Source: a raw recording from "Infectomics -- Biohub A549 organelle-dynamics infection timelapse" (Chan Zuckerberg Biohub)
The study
The archive films live A549 human lung adenocarcinoma cells carrying fluorescent organelle reporters on Mantis, a combined label-free and light-sheet microscope, with no virus, with Zika virus or with dengue virus. The listed movies with this marker cover uninfected control (well B1) and dengue virus at MOI 5 (well B2), nine fields each.

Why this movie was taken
It is one of the dengue fields, in a collection made to follow organelles over time with and without infection; it was not chosen for any event and may be uneventful. Top panel: fluorescence, green = H2B (nucleus), magenta = CAAX (plasma membrane). Bottom panel: label-free phase of the same field, one plane. No channel reports which cells are infected. 44 frames, 28.1 min apart, from 4 h to 24.13 h after infection (taking the archive's hours post perturbation as the first frame); 0.182 µm per pixel. Fluorescence is a projection that may not span the cells' whole depth, shown with gamma 0.7 and fixed contrast; the brightest parts can saturate. Bleaching, drift and focus are uncorrected. Fields of one well can overlap, so they are not independent replicates.

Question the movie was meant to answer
What, if anything, happens to the nuclei, plasma membranes and overall form of cells in a dengue-exposed well over this period, and does it differ from uninfected wells?

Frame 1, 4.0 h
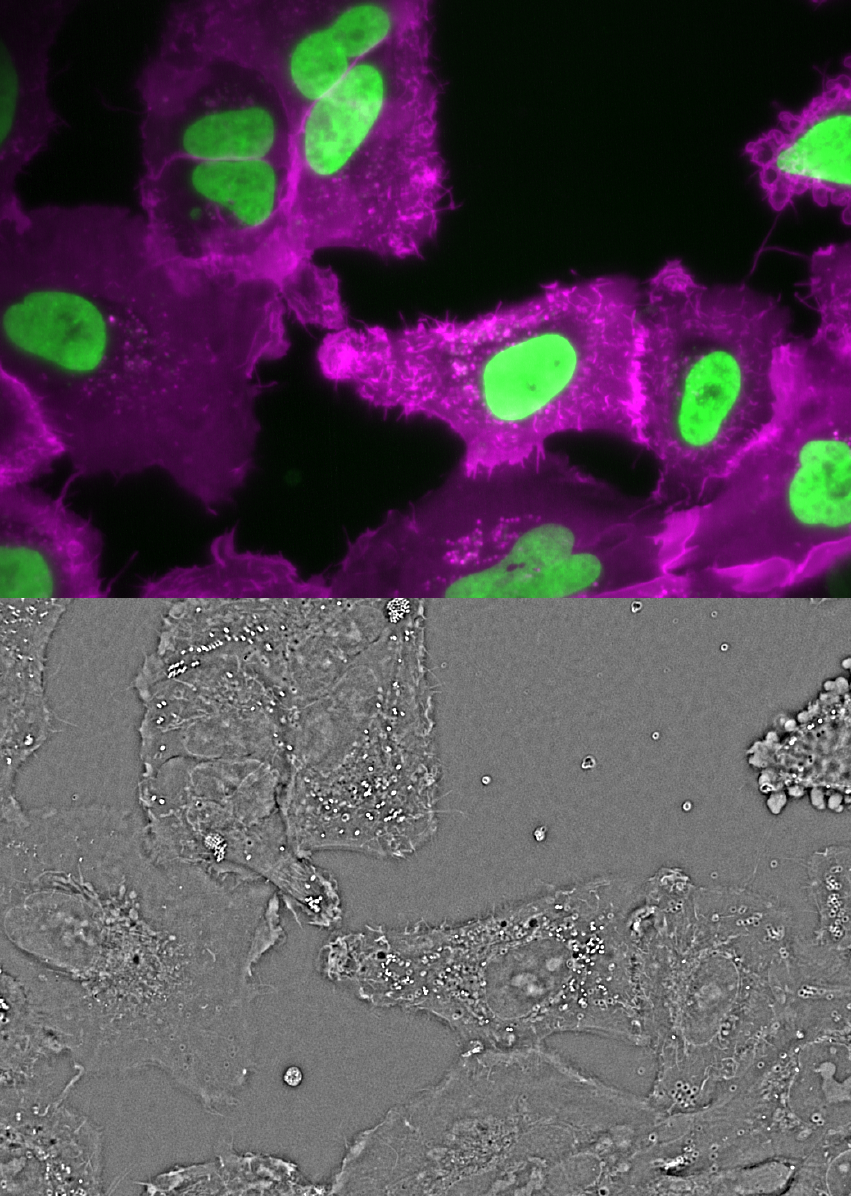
These A549 cells are flat, migratory lung carcinoma cells that keep some alveolar type II character. H2B is built into nucleosomes, so it reports chromatin and nuclear shape. The lipid-anchored CAAX reporter coats the inner face of the plasma membrane, and some of it also sits on internal membranes. Dengue enters by endocytosis and, in other work, replicates on remodelled ER over many hours, so any injury here would be indirect: retraction, blebbing, chromatin condensation or failed division. Neither marker shows who is infected.

At 4 h most cells look viable and adherent. They spread thin sheets over a subconfluent substrate, with filopodia and ruffles at free edges and CAAX-rich borders where neighbours meet. Perinuclear CAAX puncta are probably endosomal or Golgi membrane. Interphase nuclei have smooth outlines, with nucleoli visible in phase, and refractile cytoplasmic granules are probably lipid droplets or lamellar bodies. A membrane line separates two closely apposed nuclei, suggesting recently divided sisters; a small H2B body beside one is probably a micronucleus. Other nuclei are lobed, which is common in this aneuploid line.

One cell at the right margin is contracted and covered in blebs, from stress, early death or rounding around division. At this early time it cannot be pinned on dengue.

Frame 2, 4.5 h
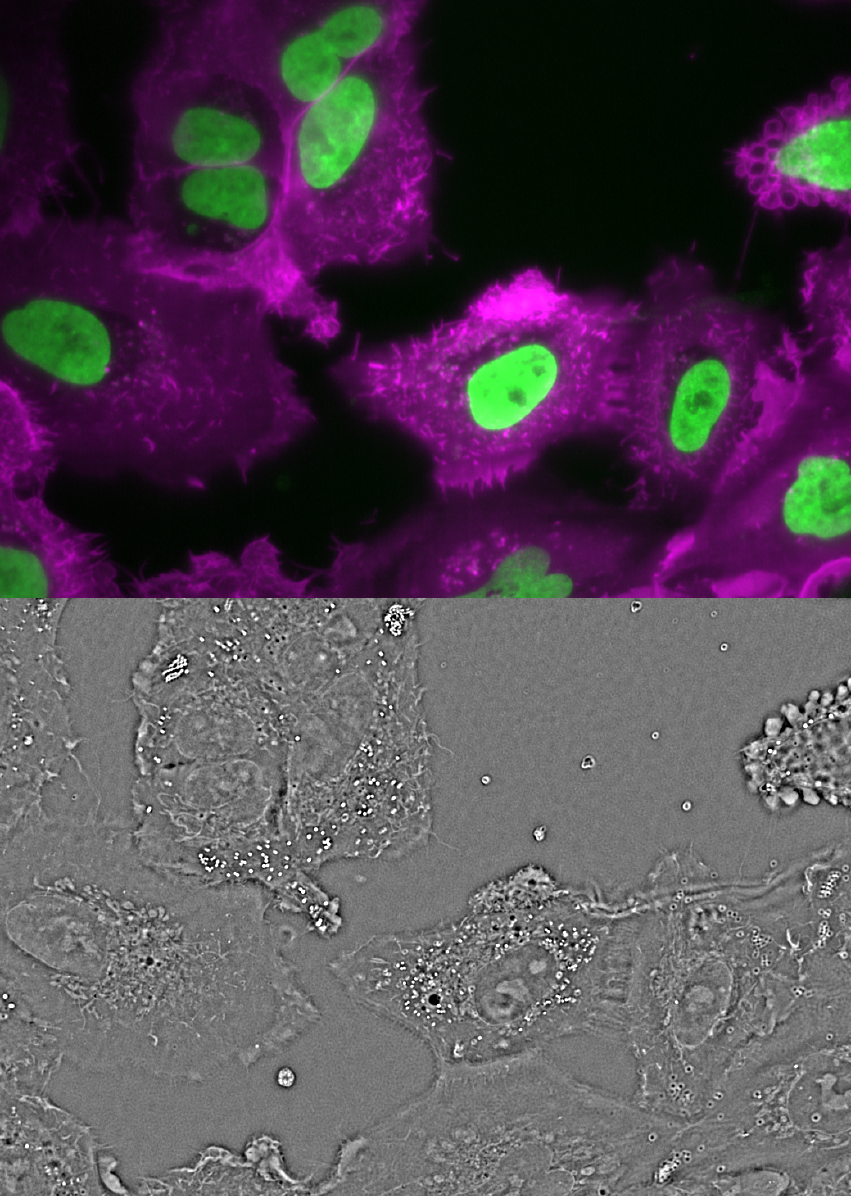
The central cell is repolarizing: it gives up one protrusion and builds another. Its blunt, CAAX-rich arm toward the gap has thinned to a flat, tapered edge, while a dense ruffle, thick and granular in phase, has formed on its upper side. Folded membrane there probably reflects a local burst of actin assembly, with folding rather than new membrane making CAAX bright. At the border with its right-hand neighbour, the continuous CAAX-rich seam has become comb-like bridges, also seen in phase. The cells are probably pulling apart on retraction fibres or remaining adhesions.

The broad cell to the left has pushed its thin lamella into the open space, and granules have gathered at the base of the tail beneath the sister pair. These look like ordinary A549 motility.

The contracted cell keeps its large CAAX-lined blebs, but its H2B shows no mitotic chromosomes or pyknosis. Sustained cortical stress is therefore more likely than division, although early death remains possible. Nothing here points specifically to dengue.

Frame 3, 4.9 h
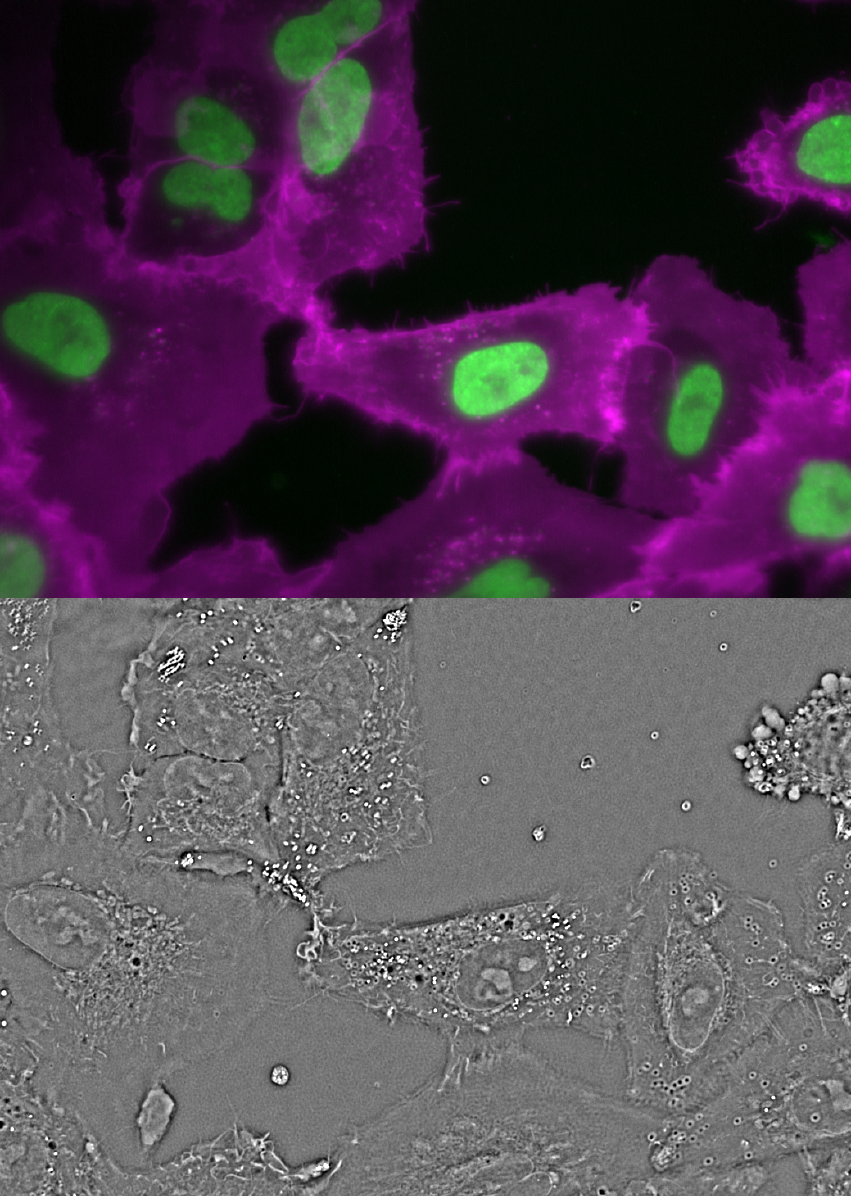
The central cell has turned its short-lived ruffle into a spread, elongated shape: the dense CAAX mound on its upper side is gone, and a tapered arm now reaches the granule-filled tail beneath the sister pair. Folded membrane and its actin were probably flattened or redeployed within half an hour, consistent with normal protrusion turnover.

The same cell has not left its right-hand neighbour. A jagged CAAX-rich front replaces the comb-like bridges, and a curved membrane line near the neighbour's nucleus suggests overlapping sheets. My earlier reading of separation now looks wrong or short-lived. Below, finger-like processes join it to the next cell.

The broad left cell has withdrawn its lamella tip from the gap while spreading toward the cells below. Fine surface texture and puncta fade in several cells at once, probably because focus shifted.

The blebbed cell still has a smooth, unfragmented nucleus, favouring continuing stress over completed apoptosis. Nothing identifies dengue as the cause.

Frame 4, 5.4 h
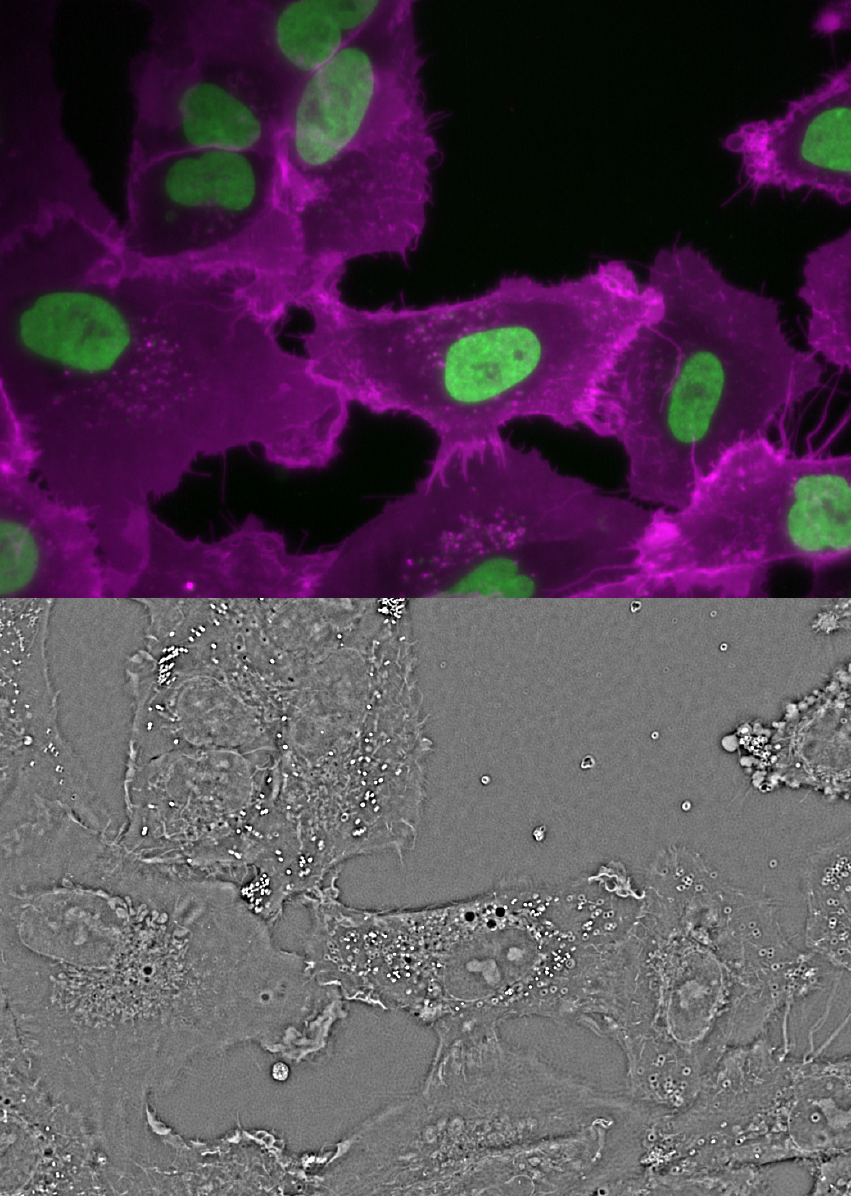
The broad left cell is advancing again. Its sheet, withdrawn half an hour ago, now fills much of the gap and meets the central cell's arm, with a CAAX-rich edge that is thick and folded in phase. Its nucleus has shifted a few micrometres the same way, so the cell body is probably following. The earlier withdrawal was thus one stroke of a protrusion–retraction cycle.

The central cell has rebuilt a ruffle at its upper right corner, and its front against the right-hand neighbour is more folded. Dark round bodies beside its nucleus in phase may be vacuoles or lipid droplets. Farther right, the lower cell has pulled back from its neighbours, leaving long, straight retraction fibres.

The blebbed cell now carries its blebs mainly at one tip and its nucleus remains intact, which fits continuing cortical stress better than advancing apoptosis. Puncta and chromatin texture have sharpened across several cells, supporting a focus shift earlier. None of this is specific to dengue.

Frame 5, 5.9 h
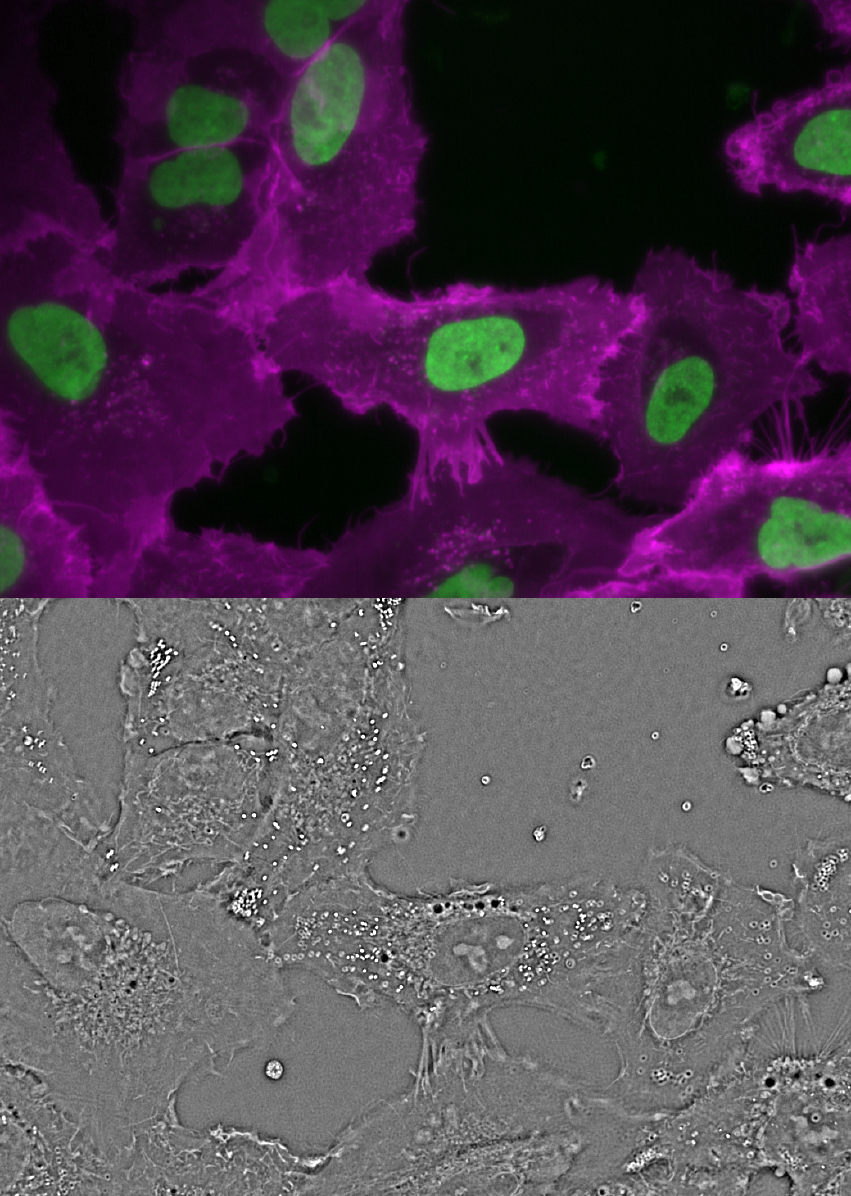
The broad left cell has entered another withdrawal phase. Its folded, CAAX-rich front is gone, and the thin sheet has pulled back several micrometres, reopening the gap. My suggestion that its body was following the lamella now looks premature, because its nucleus has moved back by about as much as it had advanced. The neighbouring nuclei moved roughly 2–3 µm the same way while debris on the bare substrate stayed put, so this is real movement, and these linked cells may be pulled along together.

The central cell has again flattened its upper-right ruffle, while its left arm has broadened, with granules along it, and closed the small hole beside the neighbouring tail. Its lower processes have lengthened into a fan as the base receded from the cell below. They are probably retraction fibres held by adhesions, although further tip extension is possible.

Beneath the sister pair, a narrow gap has opened, so that contact is loosening. The lower-right cell's fibres have also multiplied into a taut fan.

The blebbed cell keeps large blebs and an unfragmented nucleus. No cell shows injury attributable to dengue.

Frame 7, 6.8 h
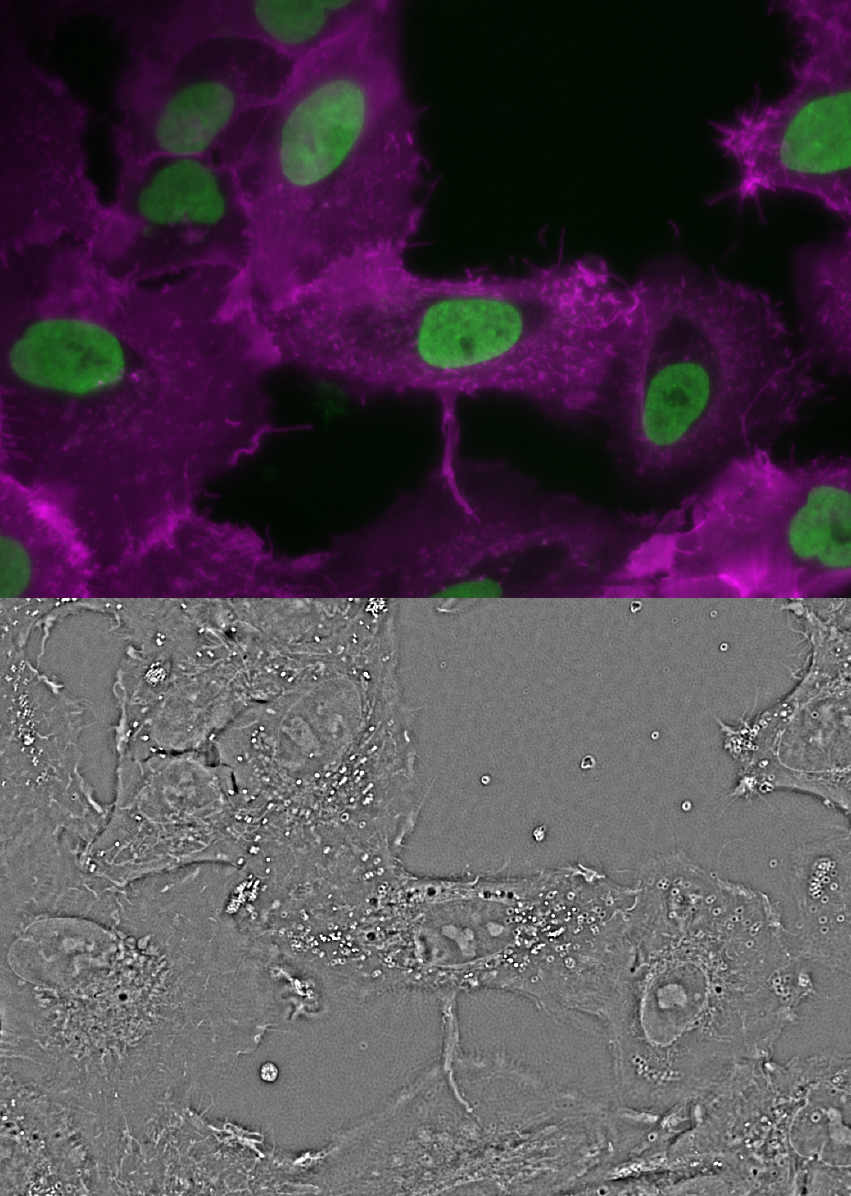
The central cell is letting go of the cell below. Its fan of processes thinned to a few straight strands by 6.3 h and then to a single tether, while its nucleus moved a few micrometres away. That supports retraction fibres over tip extension; the adhesions probably failed one after another, and some fibres may have merged. Its jagged CAAX-rich front against the right-hand neighbour has also faded, leaving worm-like folds at the upper corner, probably dorsal ruffles as protrusion there gives way. The lower-right cell's taut fan is gone too.

The blebbed cell seems to be recovering: its large blebs had largely gone by 6.3 h, and spiky, filopodium-like processes now stud its tip, around an intact nucleus. Blebs retract when actin cortex reassembles, so early death now looks unlikely.

The sister nuclei sit about 3 µm farther apart, with a sharper cleft between the cells in phase, and the broad left cell's nucleus has turned. All this fits ordinary motility; nothing identifies a dengue effect.

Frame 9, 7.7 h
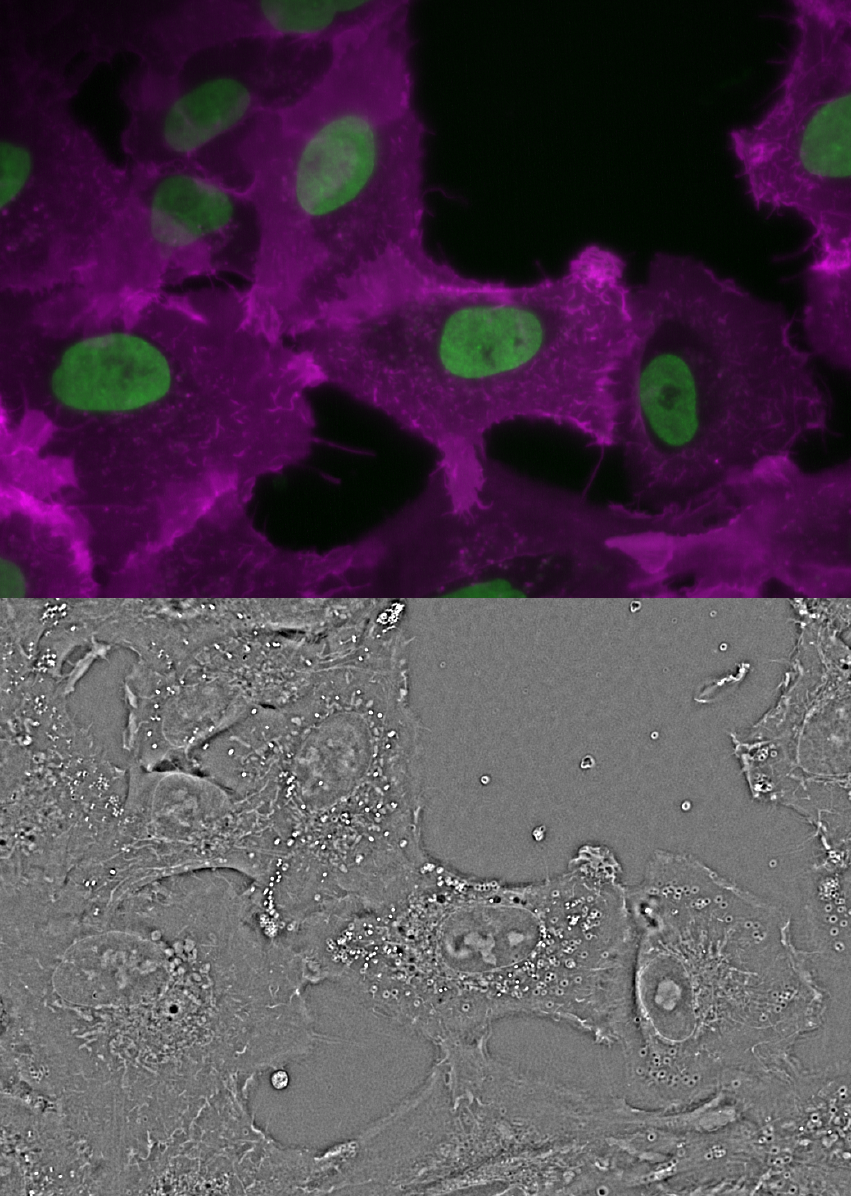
The central cell has reversed course and rebuilt its link to the cell below, so my earlier reading of it letting go was wrong or short-lived. By 7.3 h a dense, CAAX-rich ruffle with short fingers had formed near the tether's base. By 7.7 h a broad, flat foot lay over the lower cell's edge. Surviving adhesions along the tether probably guided this new actin-driven protrusion, with smooth concave edges between anchor points suggesting tension. A compact ruffle has also returned at the cell's upper right corner.

The broad left cell's sheet has regained contact with the central cell's arm, leaving fine fibres across the narrowed gap. Its nucleus has advanced about 8 µm and is now about 3–4 µm closer to the central nucleus, better evidence of body movement than before. The sister nuclei are roughly 3–4 µm farther apart.

The formerly blebbed cell has swapped most of its spikes for a broader, spread edge, supporting recovery. No nucleus in view condenses or fragments, so there is still no visible dengue-like injury.

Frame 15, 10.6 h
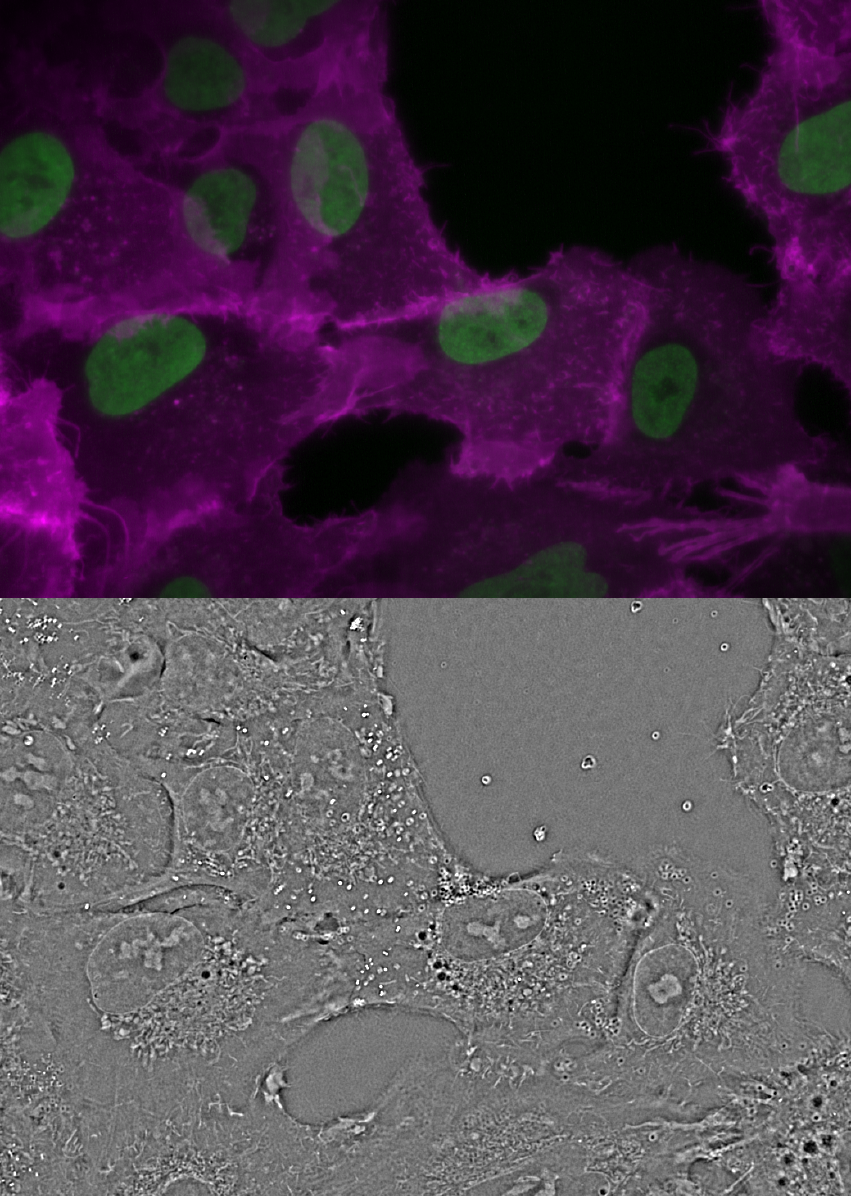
The cells are shifting from back-and-forth protrusion to sustained spreading that knits them into a more continuous sheet. The central cell's foot on the lower cell became a fingered fan, then by 9.6 h a broad pad, while the hole beside its right-hand neighbour shrank almost shut. Branched actin probably filled in between the fingers. The cell's upper-right ruffle flattened into a thin lamella by 9.1 h, and its neighbour has joined the recovered, once-blebbed cell.

The broad left cell's nucleus has come about 5 µm closer to the central nucleus, confirming body migration. The sister nuclei are roughly 7 µm farther apart. Pale CAAX bands across several nuclei suggest neighbouring sheets overlap them.

The lower-right cell instead seems to be withdrawing, its broad foot reduced to long, straight probable retraction fibres. Large dark bodies in phase near it could be lipid droplets or vacuoles, but do not identify infection. Visible nuclei remain intact.

